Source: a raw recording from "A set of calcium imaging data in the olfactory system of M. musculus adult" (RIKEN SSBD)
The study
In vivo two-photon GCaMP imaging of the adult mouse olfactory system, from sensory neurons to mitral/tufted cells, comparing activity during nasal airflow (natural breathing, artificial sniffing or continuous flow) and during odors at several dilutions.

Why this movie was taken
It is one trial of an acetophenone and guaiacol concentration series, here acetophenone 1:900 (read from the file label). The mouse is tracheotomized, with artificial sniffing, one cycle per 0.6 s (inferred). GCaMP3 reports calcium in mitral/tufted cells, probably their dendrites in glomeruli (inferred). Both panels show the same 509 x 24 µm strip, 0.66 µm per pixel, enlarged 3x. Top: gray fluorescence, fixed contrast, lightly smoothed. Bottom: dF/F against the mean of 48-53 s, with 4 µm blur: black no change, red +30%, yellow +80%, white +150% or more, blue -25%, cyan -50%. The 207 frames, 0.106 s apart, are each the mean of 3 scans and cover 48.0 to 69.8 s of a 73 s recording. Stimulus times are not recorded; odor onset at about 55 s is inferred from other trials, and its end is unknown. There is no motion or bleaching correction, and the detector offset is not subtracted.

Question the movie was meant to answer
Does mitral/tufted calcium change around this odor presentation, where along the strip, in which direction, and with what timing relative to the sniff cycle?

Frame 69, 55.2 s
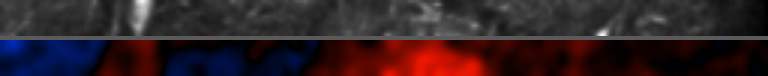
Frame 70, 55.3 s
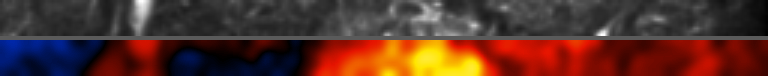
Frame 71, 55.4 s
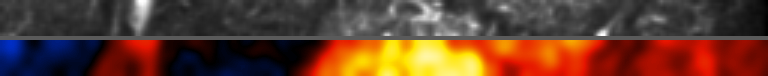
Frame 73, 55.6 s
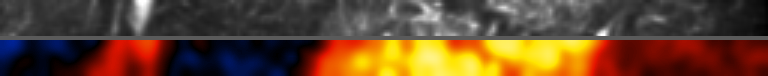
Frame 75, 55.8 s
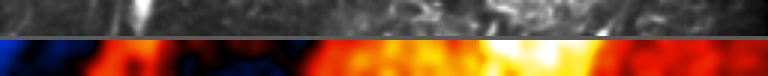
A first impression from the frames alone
The loss of airflow drive appears at least as early as the first strong excitation. Seen in frames: at 54.8 s the near end is slightly above baseline. By 55.2 s, when the core has reached only about 30%, the near end is already about as low as it becomes at 55.3 s, and the first-half neuropil has dipped too. Neither shows its expected rise. Inference: suppression produced by the excited core should lag it, and slow clearance of GCaMP3 calcium should delay it further. A deficit this early could mean a drop in airflow at the valve switch, very fast feed-forward inhibition from glomeruli outside the strip, or an ordinary sniff trough whose next rise was then prevented. These readings predict different onset times, and the fall would also test the lateral inhibition proposed in the notes.

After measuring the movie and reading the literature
Odor cancels an air-driven response within one sniff
In one mouse's olfactory bulb, in all four acetophenone trials examined, two regions lost the calcium rise that plain air normally gives them in the same sniff that first excited a nearby region, while in the single guaiacol trial that rise stayed within its normal range.

Cause cannot be tested here: there is no flow record, blank trial, sensory-axon imaging or single-scan timing. What can be tested is whether the airflow-linked rise is missing, and it is, in 4 of 4 acetophenone trials from one mouse and one field.

In plain air the mitral/tufted signal at the near end and in the tufts follows the 0.6 s artificial sniff. In the main movie the near end is at -12.0, -12.2 and -13.5% in frames 68-70 while the core goes -9.5, +35.0, +104.8%. The fall through frames 66-68 comes at the usual trough phase and is shared across regions. The abnormal part is the next rise: in frame 69 the near end should be near +5.1% and the tufts near +5.3%, but they are at -12.2 and -4.1%. That is the frame in which the core first rises.

The same happens at 1:100, 1:2700 and 1:8100. Weak points: the near end rebounds late at 1:100, was already sagging at 1:2700, and the tufts at 1:900 keep part of their rise. In the one guaiacol trial the first rise is within its usual range in both regions in the frames when it is due (z -0.8 to -0.1), although columns beside the bright process are slightly low and the rhythm shrinks later. I had first cited the guaiacol onset frame, when no rise was yet due; the fair frames agree.

A drop in airflow is unlikely but rests on that one trial and on persisting sniff modulation elsewhere. A brightness-coupled artefact is unlikely, since the strip brightens most in guaiacol. Averaging three scans limits timing to about 0.1 s but cannot erase a rise visible in earlier cycles.

The reader's argument against lateral inhibition is weak: an absent rise needs no calcium clearance and shows only when due. A preprint infers inhibition about 30 ms after earlier activation. Yet strong, earlier excitation of the middle region by guaiacol spares the first rise, so inhibition would have to come from particular glomeruli. Reduced sensory drive is about as likely; elsewhere suppressed output calcium seldom accompanied excitatory glutamate. A small dip one frame earlier in 3 of 4 trials also involves other regions and is not a lead.

Conclusion: an ordinary trough followed by a suppressed first rise, acetophenone-specific in the trials counted, mechanism and order unresolved. Odor suppression of bulb output is known; the likely source paper was not readable.

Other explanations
1. Airflow drop at valve switching, 0.06. For: timing at odor onset. Against: 1 of 1 guaiacol trials keeps the first rise; sniff-period modulation continues in core, process, middle and far regions; the far region is normal in the onset frame of 4 of 4 acetophenone trials (z 0.7, -0.6, 0.0, -0.1), though it lags near by about 46-66 ms in three of them, so that check is weak. Limit: no flow or blank record; valve delivery assumed equal.

2. Ordinary trough alone, under 0.05. It explains the fall but not the missing rise.

3. Inhibition from core or unseen glomeruli, 0.45. For: acetophenone excites core at once, guaiacol hardly (+2.3% one frame after onset); a preprint infers inhibition about 30 ms after earlier activation. Against: in guaiacol the middle region is excited about 1.4 frames (150 ms) before the expected near half-rise and far more strongly, yet the first rise survives. Inhibition from just any excited neighbour is thus unlikely; core-specific inhibition is not excluded.

4. Reduced sensory input, 0.4. For: similar first-rise loss over an 81-fold range; others seldom found suppressed output calcium in glomeruli with excitatory glutamate. Against: late near rebound at 1:100.

5. Artefact, 0.04. A brightness-coupled detector effect would be larger in guaiacol, whose strip brightens more (70.0% vs 41.5-54.0%), but guaiacol shows none. Motion and saturation: a check.

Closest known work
Nearest opened: PMC12236928 (preprint, passages): mitral/tufted responses to light-driven input fall about 30 ms into an odor response, attributed to earlier-activated glomeruli. Same: odor suppression within one sniff. Differs: the drive is light, not airflow. Left as new in what I could read: loss of an airflow-linked rise in the first odor sniff, 4 of 4 acetophenone vs 0 of 1 guaiacol trials.

PMC8059884 (opened): suppressed mitral/tufted calcium seldom occurred with excitatory glutamate; higher concentration reduced inhalation coupling of glutamate. Differs: no first-sniff comparison between neighbours in the passages read.

PMC6597857 (passages): inhalation-linked suppression, including by clean air; rapid feedforward inhibition proposed. Differs: slow artificial inhalation.

PMC11908152 (passages): more excitation goes with more suppression across mitral/tufted glomeruli. Differs: not sniff timing.

PMC7378796 (passages): sniff-locking of sensory and output neurons; calcium lags spikes by 75-100 ms.

PMC7335155 (passages): antagonism of odor mixtures in sensory neurons; only a lead for the receptor rival.

PMC6397952: opened for a word search, no match; used only as an abstract.

Iwata et al. 2017: not opened, could hold the same result.

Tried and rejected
Corrected: my first draft cited guaiacol z -0.6 and 0.0 in its onset frame as the control. That test was unfair, because the near and tuft rise was not yet due there. The fair frames are the next three, and they still show no deficit.

Fitted rhythm: poor for 1:2700, replaced by same-phase comparison. Lagged-cycle placebo test: phase-blind; near at 1:2700 not significant (0.077). Change at same phase: dip before onset only z -1.3 to -1.8 in near, against -3.2 to -5.1 at onset. Column profiles: no convincing earlier excited spot. Region choice: in seven sub-regions all 28 acetophenone values are negative (z -1.6 to -8.0); guaiacol +0.4 to -2.0.

Processing: each frame is the mean of 3 scans, which sets the 0.106 s limit and could hide or blur an order, but cannot erase a rise seen in earlier cycles. The 48.0-69.8 s excerpt leaves about ten baseline cycles. The gray panel avoids the dF/F color clipping and 4 µm blur, but is itself lightly smoothed, one plane, offset unknown: amplitudes are uncertain, timing less so.

